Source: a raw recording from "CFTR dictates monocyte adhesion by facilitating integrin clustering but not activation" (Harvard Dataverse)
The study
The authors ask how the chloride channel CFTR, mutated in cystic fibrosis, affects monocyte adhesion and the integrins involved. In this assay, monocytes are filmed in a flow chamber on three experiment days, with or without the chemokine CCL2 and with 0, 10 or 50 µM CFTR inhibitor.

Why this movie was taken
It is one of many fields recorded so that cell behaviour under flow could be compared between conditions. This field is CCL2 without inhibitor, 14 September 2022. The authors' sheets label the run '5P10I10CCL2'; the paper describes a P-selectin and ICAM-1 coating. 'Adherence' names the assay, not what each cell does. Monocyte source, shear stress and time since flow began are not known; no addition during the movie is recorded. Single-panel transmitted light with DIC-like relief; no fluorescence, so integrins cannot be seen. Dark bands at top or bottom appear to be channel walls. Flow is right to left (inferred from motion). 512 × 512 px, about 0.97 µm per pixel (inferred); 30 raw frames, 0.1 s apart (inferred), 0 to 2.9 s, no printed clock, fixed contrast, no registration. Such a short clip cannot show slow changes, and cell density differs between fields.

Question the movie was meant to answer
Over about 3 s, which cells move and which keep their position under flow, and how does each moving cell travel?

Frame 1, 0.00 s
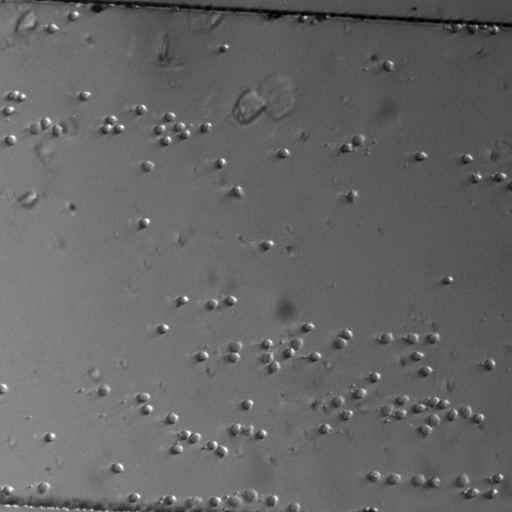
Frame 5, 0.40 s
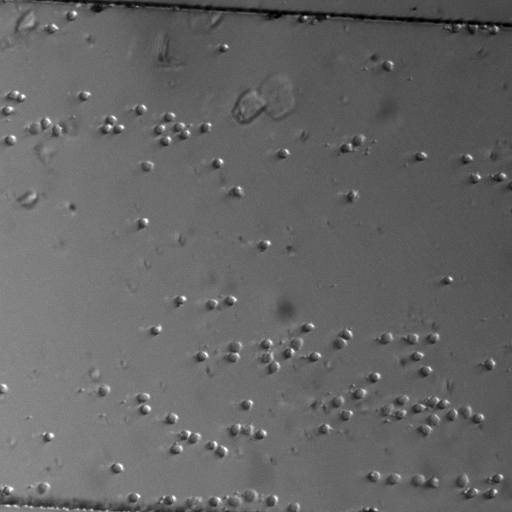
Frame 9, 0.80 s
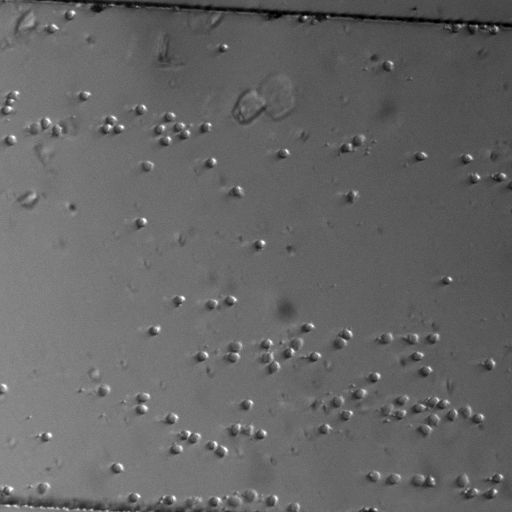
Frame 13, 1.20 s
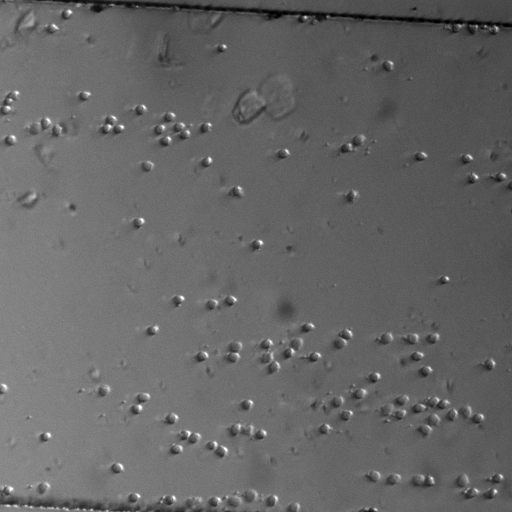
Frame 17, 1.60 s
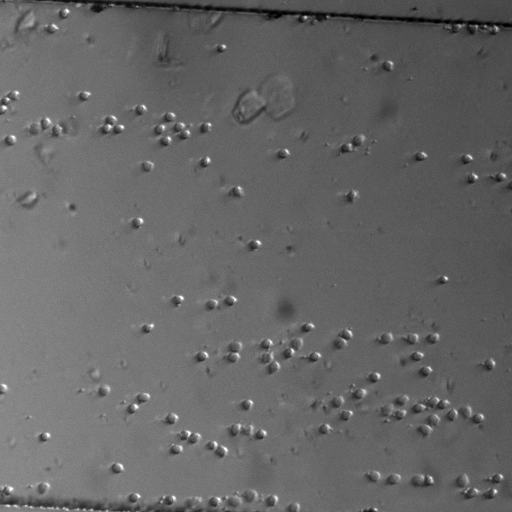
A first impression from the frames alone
Holding and slipping are almost all-or-none, with an empty gap in between. Seen: by the earlier tracking, about 90 cells stay within about 0.3 µm and 14 travel about 6 µm or more over 2.9 s, with almost nothing between, and no held cell visibly lets go. Known: selectin bonds are short-lived, so a purely selectin-held population should pause and slip along a continuum. Inference: held cells are probably in a separate state, such as integrin arrest, with little exchange between states over seconds. The sharpness of the gap says more than the fraction held.

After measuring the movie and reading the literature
With CCL2, most monocytes stop; some still roll
On a surface with the chemokine CCL2, most monocytes stayed fixed for 3 seconds of flow while a few rolled, and without CCL2 nearly all rolled; this is the expected chemokine-triggered stop, and the clean gap between stopped and rolling cells seen in this field is not clean in the two sister fields checked.

The tests that would settle the mechanism could not be run: no field lacks ICAM-1 or has integrins blocked, and 3 s cannot show slow exchange. What follows is what the pixels show.

In this CCL2 field 94 of 109 tracked cells do not move beyond tracking noise over 2.9 s, and 13 travel 5.5 to 22 µm downstream. The two tracks in between are a still cell whose tracker was pulled by a neighbour and a point on the channel wall. Imposed drifts were recovered down to 0.25 px, so creeping cells would have been detected. None of 91 held cells let go, which limits release to about 0.011 per second. The first reader's observation holds for this movie.

The gap does not generalise. Field 1 has two real cells inside it and five beyond; field 8 has 36 of 370 tracks inside, at least 15 of them stable to tracker settings, and one cell that held for about 2 s and then slid. Within this movie too it depends on time: 2 of 13 movers look still for some 0.3 s window, none for 1 s, because rolling proceeds by slow phases and jumps. Part of the gap's width comes from the few movers here being fast (median 11.8 µm, against 5.75 µm without CCL2), which field 8 does not repeat. So the first reader's view that the sharpness says more than the fraction held is not supported.

The fraction is the stronger evidence. With CCL2, 76 to 92% of tracked cells are held in three fields; without it, 1.5 to 3.4% in three fields of the same day, and the rest roll as one broad population. Held cells also show lower relief than movers in all three CCL2 fields, as flatter cells would, though apparent area separates them less well. A CCL2-dependent arrested state is the best explanation. That integrins hold the cells is inferred from the coating and established knowledge; they are not visible. Cells stuck before flow, or another difference between runs, remain possible with one day and unknown shear.

Neither averaging nor projection made the two groups, since raw consecutive frames were tracked; excerpting to 3 s does hide slow switching, and tracking omits freely flowing cells and a few rejected movers.

None of this is new biology. The nearest paper opened, from the same group, describes selectin rolling followed by chemokine-triggered β2-integrin adhesion of monocytes; CCL2 raising monocyte-line adhesion within 100 ms is also published. The source paper could not be opened. What is left is a per-cell measurement for these fields.

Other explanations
1. Cells stuck before flow or non-specifically (settled, damaged, clustered): about 10%. For: held cells are closer to neighbours in this field (16 vs 35 px) and look flatter. Against: only 1.5-3.4% are held in three no-CCL2 fields of the same day, all with more cells than this one; time since flow began is unknown.
2. One continuum of rolling speed with a small-sample gap: about 5% for the split, since 91 of 94 held tracks sit at the noise floor. It does explain part of the gap's width.
3. Selectin-only holding with long pauses: about 2%; the no-CCL2 fields roll.
4. A run difference other than CCL2 (shear, coating, time): about 5%; it cannot be excluded with one day.
5. Tracking or display artefact: below 1% for the split. It did create the two false gap tracks here and some in field 8.

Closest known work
Nearest opened: PMC13685610 (passages). Same group; monocytes roll on P- or E-selectin through PSGL-1 and after chemokine adhere firmly through β2 integrin and ICAM-1. Same: system and two-step idea. Differs: no displacement distribution in the passages read. Left as new: only the per-cell numbers for these fields, not a principle.
PMC9692129 (opened, passages): human neutrophils on P-selectin with ICAM-1 or GPIbα; tether lifetimes with two peaks (about 0.7 and 1 s); cites rolling-to-arrest within 30 s on P-selectin/ICAM-1/IL-8. Differs: single-tether events.
PMC3656870 (opened, passages): CCL2 (MCP-1) raises THP-1 adhesion to VCAM-1 within 100 ms. Differs: AFM, α4β1.
PMC9564206 (opened, passages): review; selectin rolling, slow rolling and chemokine-triggered β2 arrest as separate steps.
PMC3983478 (opened, passages): editorial on arrest chemokines.
PMC3392659 (opened; searched words found only in its reference list): review on chemokines, selectins and arrest.

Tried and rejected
Updating-template tracks of still cells gave a false spread up to about 0.7 µm; held cells were re-measured with a fixed template on three-frame averages. Main gap tracks rejected. Field 8 gap tracks re-tracked with four settings: 15 of 36 agree strictly; among the 21 that disagree, several are slow rollers seen by eye and others neighbour errors. The release at (168,466) in field 8 is visible in the kymograph.
Corrections to my first draft: all three no-CCL2 fields, not two, have more cells than this field; field 1's two gap cells are real, so the gap is empty in no sister field.
Selection: quality control rejected 3, 3, 21, 11, 17 and 10 cell-like detections (main, fields 1 and 8, then no-CCL2 field 8, no-CCL2 field 2 and inhibitor). Many look like movers, so held fractions are slightly high, too little to change the contrast. The search range of 4 px per frame misses freely flowing cells, so fractions refer to surface-held and slowly rolling cells only. Using only 30 frames hides slower switching.

